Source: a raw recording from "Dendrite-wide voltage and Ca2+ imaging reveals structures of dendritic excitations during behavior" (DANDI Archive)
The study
The authors image voltage and calcium together across the dendrites of mouse hippocampal CA2 neurons, through an implanted prism giving a side view of the dendritic tree, to ask how electrical excitations and calcium signals are organised during behaviour. AAV delivers Voltron2 (voltage, loaded with JF608 dye) and GCaMP8m (calcium).

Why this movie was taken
It is one of several recordings from different mice, not chosen for what it shows. Mouse C017, male C57BL/6J, 120 days; session XW_C017_VR2. Only GCaMP8m is shown (brighter as calcium rises), by spinning-disk one-photon imaging of one or a few labelled neurons; the 1 kHz voltage channel is not shown. Top: fluorescence, fixed contrast. Bottom: same field as dF/F against each pixel's 30th percentile in the clip, -2% (black) to +53% (white), smoothed, slow fading divided out. Each frame averages 12 raw frames (about 0.29 s), so faster events are blurred; 200 frames, 0 to 57.52 s, an excerpt of a longer recording. Rigid motion correction was applied; leftover motion can outline edges and specks. Scale not recorded; the view may be rotated or mirrored. No usable behaviour or reward times.

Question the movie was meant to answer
Does calcium change in the labelled cells during this minute, and if so, where in the field, when, and over what extent?

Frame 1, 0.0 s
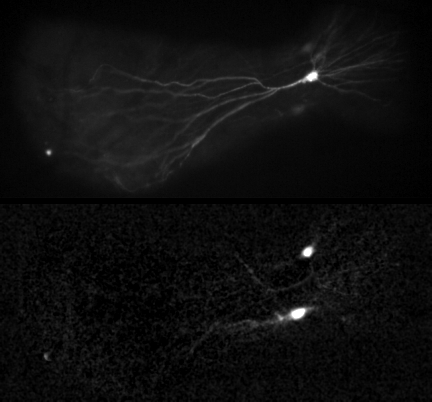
These are CA2 pyramidal neurons in side view. The brightest cell sends short basal dendrites fanning out to one side of its soma, and on the other side a short apical trunk that soon splits into long branches, probably crossing stratum radiatum toward lacunosum-moleculare. Two much dimmer somata lie on either side of it. In CA2 generally, proximal apical and basal dendrites receive CA3 and CA2 input, and distal tufts receive entorhinal input. Spikes starting near the soma can travel back into dendrites and open voltage-gated calcium channels, while NMDA receptors and local dendritic spikes can admit calcium in single branches. GCaMP8m reports the resulting calcium, so the test is whether rises stay in a soma or branch or fill the whole tree.

As the clip opens, the two dim neighbours, not the bright cell, hold raised calcium: both somata saturate the dF/F scale. The lower one's rise continues along its apical dendrites, fading with distance, which suggests recent spiking that invaded the proximal tree; its onset precedes the clip. The bright neuron's soma sits near baseline despite its strong raw fluorescence, which mainly reflects expression. A faint line along its trunk could be a weak calcium rise, a neighbour's process or residual motion.

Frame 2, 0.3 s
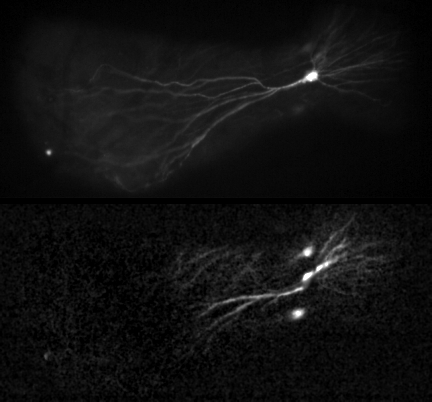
A new, tree-wide calcium rise appears within one frame, while the two neighbours' rises decay. It runs as an almost continuous chain from several basal branches, past the bright soma, and into the proximal apical dendrites, fading distally. Near-simultaneous calcium on both sides of a soma suggests spikes, perhaps a burst, backpropagating and opening voltage-gated channels, though 0.29 s averaging hides where it began and voltage is not shown.

The active cell is not the bright neuron but a fourth, dimmer pyramidal cell that overlaps it. Its trunk runs just beside the bright trunk near the soma, then crosses it, and its apical branches pass between the bright cell's branches, along faint processes of their own in the raw view. The bright soma's core and its uppermost apical branches stay near baseline. A compact hot patch pressed against the bright soma is probably the active cell's own soma, and the one on the basal side the stem of its basal dendrites.

The lower neighbour's dendrites have faded to near baseline while its soma remains raised, consistent with faster clearance from thin processes. Faint, fine, roughly parallel branches farther out on the apical side also light up, with no visible soma.

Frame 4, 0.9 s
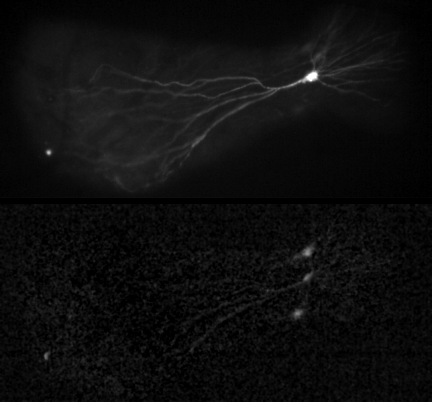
The tree-wide calcium event is over almost as soon as it appeared, with no sign of renewed spiking. The active cell's basal and apical dendrites lose most of their signal within about 0.3 s, leaving only faint proximal stretches on both sides, and these fade further by 0.9 s. A compact spot against the edge of the bright soma outlasts them, dimming in steps as the two neighbours' somata do. This spot is probably the active cell's own soma, which strengthens the case for a fourth, overlapping neuron. Thin dendrites have more membrane for their volume, so pumps and exchangers can clear calcium faster there, and diffusion into the soma may contribute less.

Both neighbours continue to decay, the upper one with a short apical stub still faintly raised. By 0.9 s, faint lines trace several of the bright cell's apical branches. They could be a weak calcium rise, but thin lines along bright processes may equally be residual motion, so I would not call this an event.

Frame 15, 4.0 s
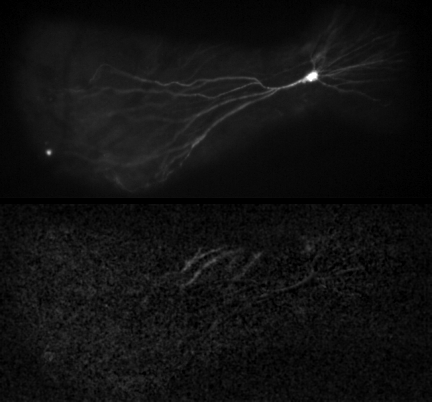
A separate group of dendrites takes up calcium at the end of this interval, after about two quiet seconds. Several thin, roughly parallel branches beside the bright cell's apical arbor, on the upper neighbour's side, are at baseline at 3.5 s and clearly raised at 4.0 s. They do not follow the bright neuron's branches, and the raw view shows only faint strands there, so a dim cell probably owns them. Several branches rising together suggests backpropagating spikes in a neuron whose soma lies out of focus or out of view, but local dendritic input is possible. The upper neighbour's soma is only faintly raised, with no visible continuous link to them.

Before this, both neighbours' somata and the active cell's spot decayed close to baseline by about 2 to 3 s, with no visible renewed rise. Lines along the bright cell's processes kept changing branch and edge while an isolated speck showed a shifting crescent, so residual motion is the likelier explanation for those lines, including at 0.9 s.

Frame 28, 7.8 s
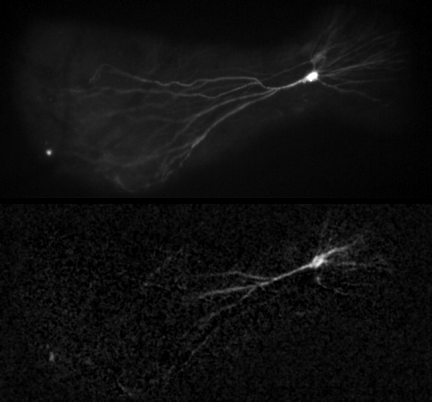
A dim pyramidal neuron beside the bright one fires a strong calcium event, weak at 7.5 s and full at 7.8 s, across its soma, apical trunk, proximal apical branches and basal dendrites. Its soma now stands out between the bright soma and the upper neighbour, with a trunk running parallel to the bright cell's. The bright soma itself stays dark, so the event is not the bright neuron's. A burst of backpropagating spikes fits calcium on both sides of a filled soma. The signal fades along the apical branches, where spikes may weaken, or labelling may be too faint. The overlapping cell of 0.3 s is a different neuron: its soma patch and its lower trunk stay at baseline here.

The parallel dendrites active at 4.0 s had dimmed by 4.3 s, a brief event. In that same frame a single steep branch crossing the bright cell's apical arbor rose faintly, again without a visible soma, and it was gone by 4.6 s. From then until 7.2 s no clear event occurred. A spot at the basal edge of the bright soma persisted with a line along its basal branch and the speck's crescent, which suggests residual motion. It lies on the opposite side of the soma from the decaying spot of 0.9 s.

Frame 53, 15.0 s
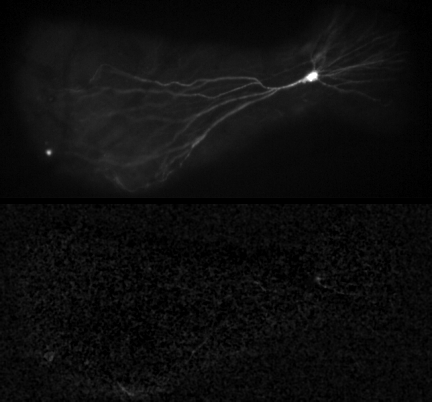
A fifth neuron fires first, then the overlapping cell. At 12.1 s a soma between the bright cell and the lower neighbour saturates the dF/F scale and brightens in raw fluorescence, with calcium running out along its apical dendrites. It decays over about 1.5 s while its dendrites empty within a frame. It is not the lower neighbour, whose soma lies farther from the bright cell and stays quiet. Calcium filling a soma and its dendrites together fits a short burst of backpropagating spikes.

The overlapping cell's third-of-a-second rise follows at 12.4 to 12.7 s, filling its basal branches, the two patches beside the bright soma, its trunk and the lower group of apical branches, and its dendrites are nearly empty by 13.0 s. This repeats the 0.3 s event and differs from the 7.8 s cell's route, which had returned to baseline by 8.1 s. One 0.29 s frame separates the two cells' onsets, so shared input is possible but a single sequence cannot show it. The parallel branches on the upper neighbour's side are faintly raised from 12.1 to 12.9 s.

At 13.9 s a forked set of branches farther out in the apical field rises for a single frame, without a visible soma. Its layout differs from the parallel group of 4.0 s, so it is probably another cell's. By 15.0 s the field is quiet. The persistent spot and basal line at the bright soma still look like residual motion.

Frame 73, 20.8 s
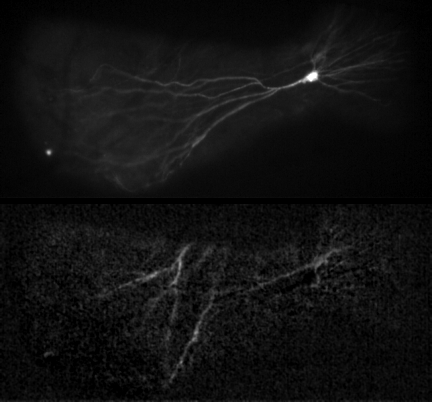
Several cells take turns. At 15.3 s the soma between the bright cell and the lower neighbour fires strongly again: it saturates the scale, its apical dendrites fill, and it then decays over about 1.5 s while the dendrites clear within a frame or so. This fits a short spike burst, as at 12.1 s.

At 17.6 s a blurred, out-of-focus soma on the apical side of the upper neighbour rises faintly with diffuse branches running into the apical field, so it probably belongs to a deeper pyramidal cell. At 17.9 to 18.2 s the overlapping cell repeats its tree-wide event in basal branches, the two patches flanking the bright soma and the lower apical group, and the dendrites are empty by 18.8 s. The parallel branches on the upper neighbour's side rise at 17.9 s only, so their owner fired together with this cell or is the same cell.

Steep branches crossing the bright cell's apical arbor flash at 19.4 s, drop at 19.7 s, then climb from 19.9 to a peak at 20.5 s. They do not follow the bright cell's branches and show no soma, so other neurons probably own them. Sustained firing or dendritic input could drive the climb. At 20.8 s the dim pyramidal neuron beside the bright one adds a weak event in its soma, trunk and a basal dendrite. Diffuse brightening around the branches leaves a contribution from focus open.

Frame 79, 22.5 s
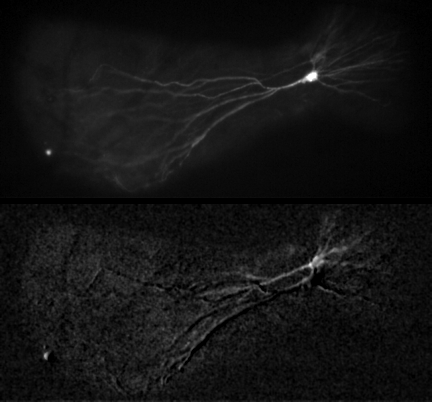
The dim pyramidal neuron beside the bright one fires again, the likely cause of the calcium rise that appears between 22.3 and 22.5 s. Its soma, a trunk parallel to the bright cell's, proximal apical branches and several basal dendrites light up together, the same layout as at 7.8 s, so it is probably the same cell. Calcium on both sides of the soma again fits backpropagating spikes. The tissue has also shifted, as the speck's crescent and the paired edges along the bright cell's branches show. A similar shift at 21.4 s, however, produced edges without this soma and trunk, so the rise is not motion alone. The bright soma stays dark. The blurred soma on the apical side of the upper neighbour also begins to rise.

Earlier, the steep crossing branches nearly vanished by 21.1 s, partly returned at 21.7 s and were gone by 22.0 s. The tissue lay in almost the same place at 21.7 and 22.0 s and the bright branches were equally sharp, so brief renewed activity explains this flicker better than sideways movement, although a small focus change cannot be ruled out.

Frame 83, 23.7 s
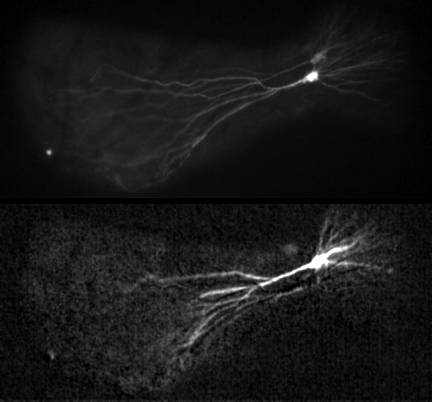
The dim pyramidal neuron fires repeatedly, and its calcium invades the tree further. After the modest rise at 22.5 s fades by 22.8 s, a much larger one at 23.1 s saturates the soma, trunk and thickest basal dendrite and reaches long apical branches. By 23.4 s many dendrites have dimmed while the soma stays saturated, then the whole tree refills at 23.7 s. Three rises about 0.6 s apart suggest successive spike bursts rather than one slow calcium plateau, though focus shifts may exaggerate the dip. The larger rises probably reflect more spikes per burst, with calcium left in the soma adding to the last. The soma also brightens in raw fluorescence, which supports a real response beyond shifting edges.

At 23.7 s the lower apical branches brighten too. Some belong to this cell, but the overlapping cell's lower trunk and basal stem also begin to rise, so it probably contributes. The blurred soma on the apical side of the upper neighbour rises faintly alongside the dim neuron, while the upper neighbour itself stays near baseline; the bright soma shows no comparable rise.

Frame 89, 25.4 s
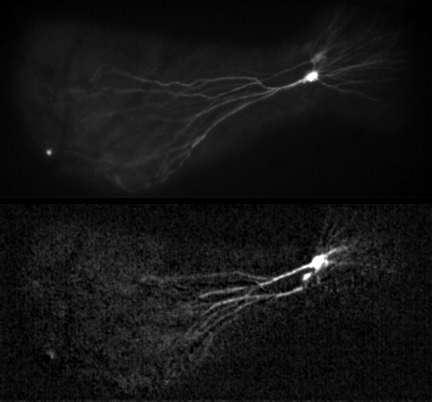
The dim pyramidal neuron keeps its whole tree loaded with calcium until 25.1 s, then begins to clear it. Its dendrites earlier emptied within a few tenths of a second, so this long elevation probably needs repeated spike bursts or sustained depolarisation. The soma saturates the scale throughout, hiding individual bursts. By 25.4 s its basal and apical branches have dimmed while soma and trunk stay high.

The overlapping cell joins in. The patch against the bright soma, a lower trunk and its fan of apical branches brighten at 24.0 s, fade by 24.3 to 24.6 s, then rise again at 24.9 to 25.1 s. The first rise coincides with tissue movement, but the second has much weaker edge artefacts, supporting real, independently timed activity. The layout matches the events of 0.3, 12.7 and 17.9 s.

While that lower trunk is faint, a branch from the dim neuron's trunk still enters the lower apical field, so some branches there are its own. The faint rise of the blurred soma beside the upper neighbour fades.

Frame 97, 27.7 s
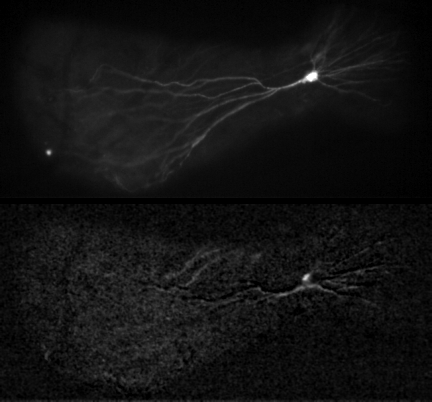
Activity passes from the dim pyramidal neuron to the overlapping cell. At 25.7 s that second cell loads its lower trunk, apical fan and basal branches strongly, just as calcium drains from the dim neuron's trunk. By 26.3 s the dim neuron's trunk is near baseline and its soma has largely faded, in raw fluorescence too, so its prolonged firing has probably stopped.

The second cell's tree stays raised, weakening by 26.9 s, then refills strongly at 27.2 s before fading through 27.5 s and almost emptying at 27.7 s. Its earlier events cleared within a second or so, so this renewed rise points to repeated spike bursts rather than a single burst with a slow tail. The tree is bright at 27.2 s with little tissue movement. With the dim neuron's trunk quiet, most of the lower apical fan and several basal branches can be assigned to this cell.

The parallel branches on the upper neighbour's side are faintly raised at 26.3 s, weak after that, and clearer at 27.7 s just as this tree empties, which favours a separate owner.

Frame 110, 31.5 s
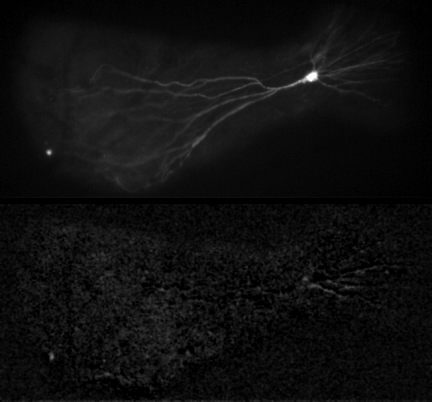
The overlapping cell fires at least three more strong, brief tree-wide events. At 28.0 s calcium refills its basal branches, the patches flanking the bright soma, its trunk and the lower apical fan; the dendrites empty by 28.3 to 28.6 s. It fires again at 29.5 s, drops at 29.8 s, and rises once more at 30.1 s, when the tree refills before shortening at 30.3 s. By 30.9 s its dendrites are back near baseline. Thin branches clear within a frame or two each time while the soma patch stays high longer, which again fits short backpropagating bursts with faster clearance in thin processes. The dim pyramidal neuron's trunk stays quiet throughout, so the two cells are not locked together.

The parallel branches on the upper neighbour's side are raised at 28.0 s together with this tree, peak at 28.6 s when the tree is nearly dark, and are dark at 29.5 s when it lights up again. This separate timing makes a shared cell, which I left open at 20.8 s, unlikely.

The paired lines along the lower apical branches at 28.3 to 28.9 s, and the basal lines left at 31.5 s, are probably motion.

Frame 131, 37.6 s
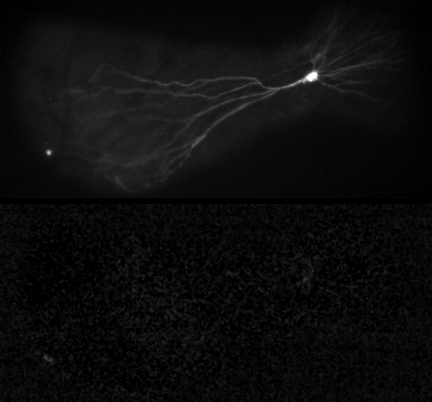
The labelled neurons are mostly silent over these six seconds. Neither the dim pyramidal neuron nor the overlapping cell shows its tree-wide calcium pattern at any point. After the dense activity of 22 to 30 s, this looks like a genuine pause in bursting, and its return to baseline shows that both cells cleared their calcium load. What caused the pause, such as less input, more inhibition or a change in behaviour, cannot be told here.

The one candidate response is a faint, rounded rise at 35.6 s in the blurred soma on the apical side of the upper neighbour, gone within about half a second and without clear dendrites. A few spikes in that out-of-focus cell are possible; the upper neighbour itself stays at baseline.

Lines along the bright cell's trunk, lower apical branches and soma edge from 33.5 to 36.4 s have dark partners and fade as the tissue settles, so they are probably motion. Diffuse signal across the apical field also declines slowly, perhaps from out-of-focus neuropil or a focus drift.

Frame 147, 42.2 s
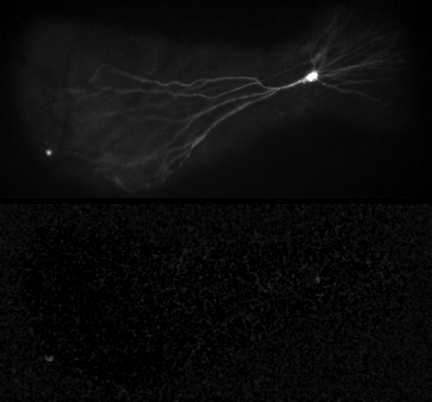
The lower neighbour fires strongly after the pause, while the other labelled cells remain quiet. At 39.9 s its soma saturates the dF/F scale and brightens in raw fluorescence too, with calcium extending along its apical dendrites and faintly into basal branches on the other side. A thin oblique branch also lights up, crossing the bright cell's trunk. It meets a second, compact hot spot just along the apical side of the soma. That spot empties within one frame while the soma still holds about half its signal, as it did after 0.0 s, so it is probably the branch point of a thick proximal dendrite rather than a second soma.

Calcium on both sides of a filled soma again fits a backpropagating spike burst. The distal fading may reflect weaker spikes, or too little indicator to see. The cell goes from baseline at 39.6 s to saturation at 39.9 s, is down to about half at 40.2 s and nearly at baseline by 40.8 s, so the burst was probably short.

The tiny spot at the bright soma's edge from 41.3 to 42.2 s is probably residual motion.

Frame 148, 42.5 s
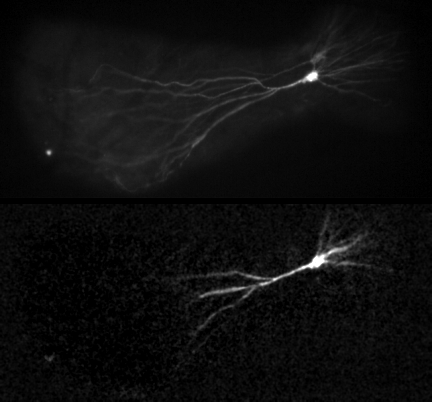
The dim pyramidal neuron beside the bright one fires again, its first clear event since its prolonged activity ended around 26 s. Between 42.2 and 42.5 s calcium goes from baseline to scale-saturating in its soma and most of its trunk, and fills basal dendrites of differing strength, the thickest being brightest. The soma also brightens in raw fluorescence, and edge artefacts are slight, so this is a real rise. Calcium on both sides of a filled soma within one frame again fits a backpropagating spike burst, although the averaging hides where it began.

With the overlapping cell quiet, this neuron's own apical tree is unusually clear. The trunk splits into at least three branches, one heading into the lower apical field, which supports the assignment at 25.4 s. All fade or end well short of the distal field, so spikes may weaken there, or the thin branches may be too dim or out of focus. The lower neighbour fired over 2 s earlier and stays dark now, so the two were not synchronous here.

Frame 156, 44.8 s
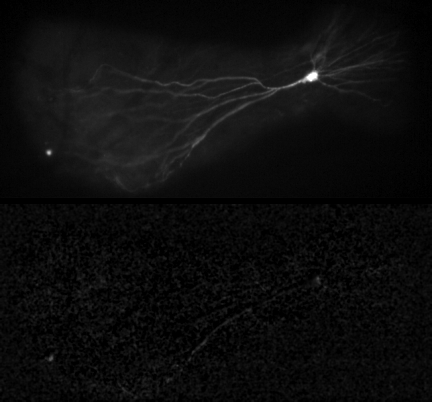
Calcium activity passes from the dim pyramidal neuron to other cells within one frame. By 42.8 s the dim neuron's soma, trunk and branches have dimmed, while the overlapping cell lights its two patches flanking the bright soma, its lower trunk, apical fan and some basal branches; this tree stays full at 43.1 s, when the dim neuron's trunk is quiet. Such close timing could reflect shared input or a connection between them, but one sequence cannot separate these from chance.

The parallel branches on the upper neighbour's side rise at 42.8 s too, as at 17.9 s, and are gone at 43.1 s while the tree is still full. With their separate timing at 28.6 s, a separate neuron that often fires alongside fits better than a shared cell.

By 43.4 s nearly all dendrites have emptied, leaving a short proximal trunk and the patch at the bright soma, which decays smoothly to 44.5 s. This slower clearance, like that of the neighbours' somata, supports the patch being the overlapping cell's own soma.

The thin apical lines at 44.5 to 44.8 s appear as the speck's crescent changes, so they are probably motion.

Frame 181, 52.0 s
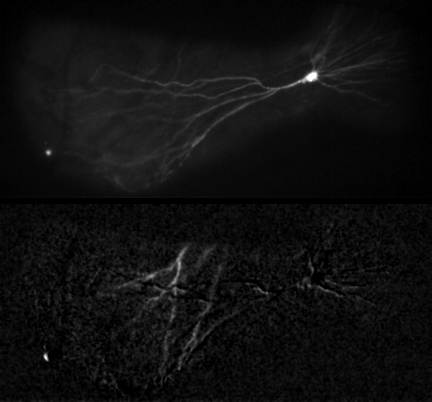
Most of the interval is quiet, then steep dendrites crossing the bright cell's apical arbor become active, faintly at 50.9 s and abruptly, with clear forks, between 51.4 and 51.7 s, holding to 52.0 s. They repeat the branches seen at 20.5 s and again show no soma, so one or more other neurons probably own them. Calcium entry through a burst of firing or local dendritic input could produce this. The rise at 51.7 s came with almost no sideways tissue movement, and the displacement that strengthens the edges around the bright soma comes only at 52.0 s. Real calcium is therefore likelier than movement into focus, though a small axial shift cannot be excluded.

Earlier, the soma between the bright cell and the lower neighbour shows a small rise at 46.8 s, followed at 47.1 s by the blurred soma on the apical side of the upper neighbour, with diffuse branches running into the apical field, as at 17.6 s. Both are brief, so weak firing is plausible. At 49.4 to 49.7 s a weak, diffuse rise covers the dim pyramidal neuron's soma and its basal side. Its trunk is unclear, so weak activity there, or in a cell out of focus, is possible.

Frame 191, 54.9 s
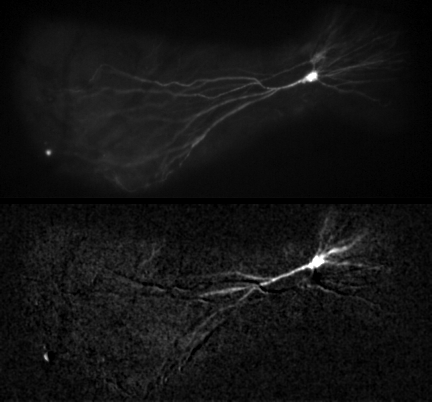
The dim pyramidal neuron beside the bright one fires strongly again, about 12 s after its last clear event. A faint rise traces its trunk and a basal dendrite at 54.1 s and is gone by 54.3 s. By 54.9 s its soma and proximal trunk saturate, and its soma brightens in raw fluorescence too. Calcium also fills basal dendrites, the thickest most strongly, and at least three apical branches, one heading into the lower field. This repeats the 42.5 s layout and again fits a backpropagating burst that weakens distally. The small rise before a large one recalls 22.5 to 23.1 s, perhaps a few spikes followed by a fuller burst. The bright soma stays dark.

Earlier, the steep crossing dendrites stay raised to 52.6 s, drop by 52.9 s, are dark at 53.2 s, return at 53.5 s and are gone again by 53.8 s. The tissue stays in nearly the same displaced position from 52.9 to 53.8 s and the branches also flicker in raw fluorescence, so separate bursts of calcium entry explain this better than movement, although a focus shift is not fully excluded.

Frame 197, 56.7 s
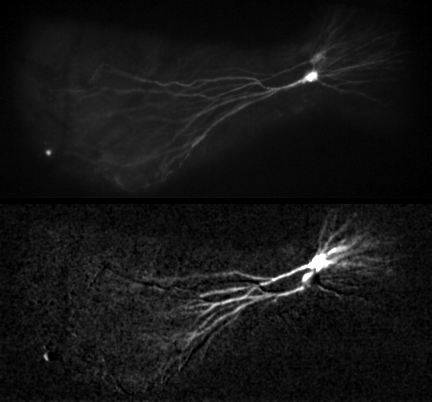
The dim pyramidal neuron stays loaded with calcium throughout, and the overlapping cell joins it within one frame. The dim neuron's soma and proximal trunk stay saturated for nearly 2 s, so repeated bursts or sustained depolarisation is again likelier than one short burst. Its apical branches brighten at 55.2 s, and the branches in the lower field fade by 56.1 s while the trunk stays high, as expected if distal invasion is weaker or clearance faster there.

By 56.7 s the overlapping cell fills its patches flanking the bright soma, lower trunk, apical fan and additional basal branches. This abrupt rise fits a backpropagating burst. It has also followed the dim neuron's activity at 24.0 and 42.8 s, perhaps through shared input, but it has fired without that neuron too.

Forked, steep distal branches rise from 55.2 to 55.8 s. The blurred soma on the apical side of the upper neighbour rises over the same frames, as it did beside the dim neuron's long episode at 22.5 to 25 s, but the steep branches rose without it at 51.7 s, so it is not clearly their owner. A small tissue movement at 55.5 s may exaggerate them. The lower neighbour shows a faint, single-frame rise at 56.1 s.

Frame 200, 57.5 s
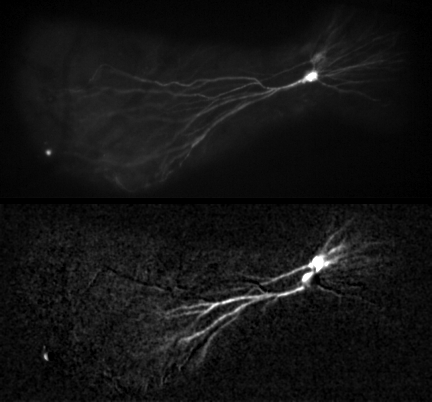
The clip ends as it did around 25.7 s, with activity passing from the dim pyramidal neuron to the overlapping cell. The dim neuron's trunk and apical branches stay strong at 56.9 s, then dim through 57.2 and 57.5 s, and its basal dendrites shrink, while its soma still saturates. Its firing is therefore probably ending, with the thin processes clearing first.

The overlapping cell's lower trunk and apical fan weaken at 56.9 s, then refill strongly at 57.2 s and hold to the last frame, suggesting a second burst or renewed firing. The opposite changes in two adjacent trees are hard to explain by a shared focus shift, so they support separate neurons. Inhibition of one by the other is possible but untested here. Faint parallel branches on the upper neighbour's side also appear at 57.2 s and vanish by 57.5 s, again alongside this cell's rise, as at 17.9 and 42.8 s, so shared drive stays open.

The overlapping cell's decay lies beyond the clip. Its branches run between those of the bright neuron, whose soma core stays near baseline to the end.

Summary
CA2 pyramidal neurons turn electrical activity into dendritic calcium signals. Spikes starting near the soma can invade both dendritic trees and open calcium channels, and pumps and exchangers then clear the load; in CA2, entorhinal input can also trigger dendritic sodium spikes that drive firing [PMC4270080]. Here calcium rose mostly in brief events spanning soma or trunk, basal dendrites and proximal apical branches, usually within one or two 0.29 s frames. This fits backpropagating bursts, although no voltage is shown. Thin branches usually emptied before somata, as in cortical neurons [PMC6974354].

At least six cells were active. The two flanking neighbours were already raised at 0.0 s, and the lower one fired strongly again at 39.9 s. A separate soma between it and the bright cell fired strongly at 12.1 and 15.3 s. The dim pyramidal neuron fired at 7.8, 20.8 (weakly), 22.5 and 42.5 s, with prolonged episodes at 23.1–25.4 and 54.9–57.5 s. A cell overlapping the bright neuron was active at 0.3, 12.4–12.7, 17.9, 24.0, 24.9–27.5, 28.0, 29.5, 30.1, 42.8 and 56.7–57.5 s. A blurred soma beside the upper neighbour rose faintly, for example at 17.6, 35.6 and 47.1 s. Clear strong events were absent from about 31 to 39 s. The bright soma showed no clear rise. Some lines along its processes were residual motion.

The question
Calcium does change, and the movie answers clearly for several cells. The best evidence is 42.5 s, when the dim pyramidal neuron alone fills its soma, trunk, several basal dendrites and at least three apical branches, fading distally. At 0.0 s both neighbours' somata are raised, the lower with its apical dendrites. At 57.5 s two adjacent trees are active together, while 15.0 s is nearly quiet. The overlapping tree is not the bright neuron's: its trunk crosses the bright trunk and its branches run between the bright ones. Less certain are the weak rises in the blurred soma and the separate apical branches without visible somata. The steep ones (20.5, 51.7, 53.5 s) flicker without matching sideways movement, which favours real calcium, but a small focus change is not excluded. Averaging hides where events start.

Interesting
1. The overlapping cell rose strongly as the dim neuron declined or soon after it became active (24.0, 42.8, 56.7 s). Shared input with different delays, or a local connection, could explain this. Confidence is low: within this clip the lagged overlap only marginally beats circularly shifted versions (p about 0.04 for levels, 0.15 for onsets), and the overlapping cell also fired without the dim neuron. Spikes from the voltage channel over the full recording, against shuffled times, would test it; paired recordings would test connection.

2. The brightest neuron stayed near baseline for the whole minute while dimmer cells around it fired. It may simply have been silent, or heavy indicator expression may buffer its calcium or saturate its signal. Confidence is low between these. Its spikes in the voltage channel would decide.

3. The dim neuron's calcium fades before the distal apical field even during strong events (42.5 s). Spikes may weaken there, but low signal or focus could mimic this; confidence is moderate. Voltage along the same branches, with brighter, sparse labelling and several focal planes, would separate these.

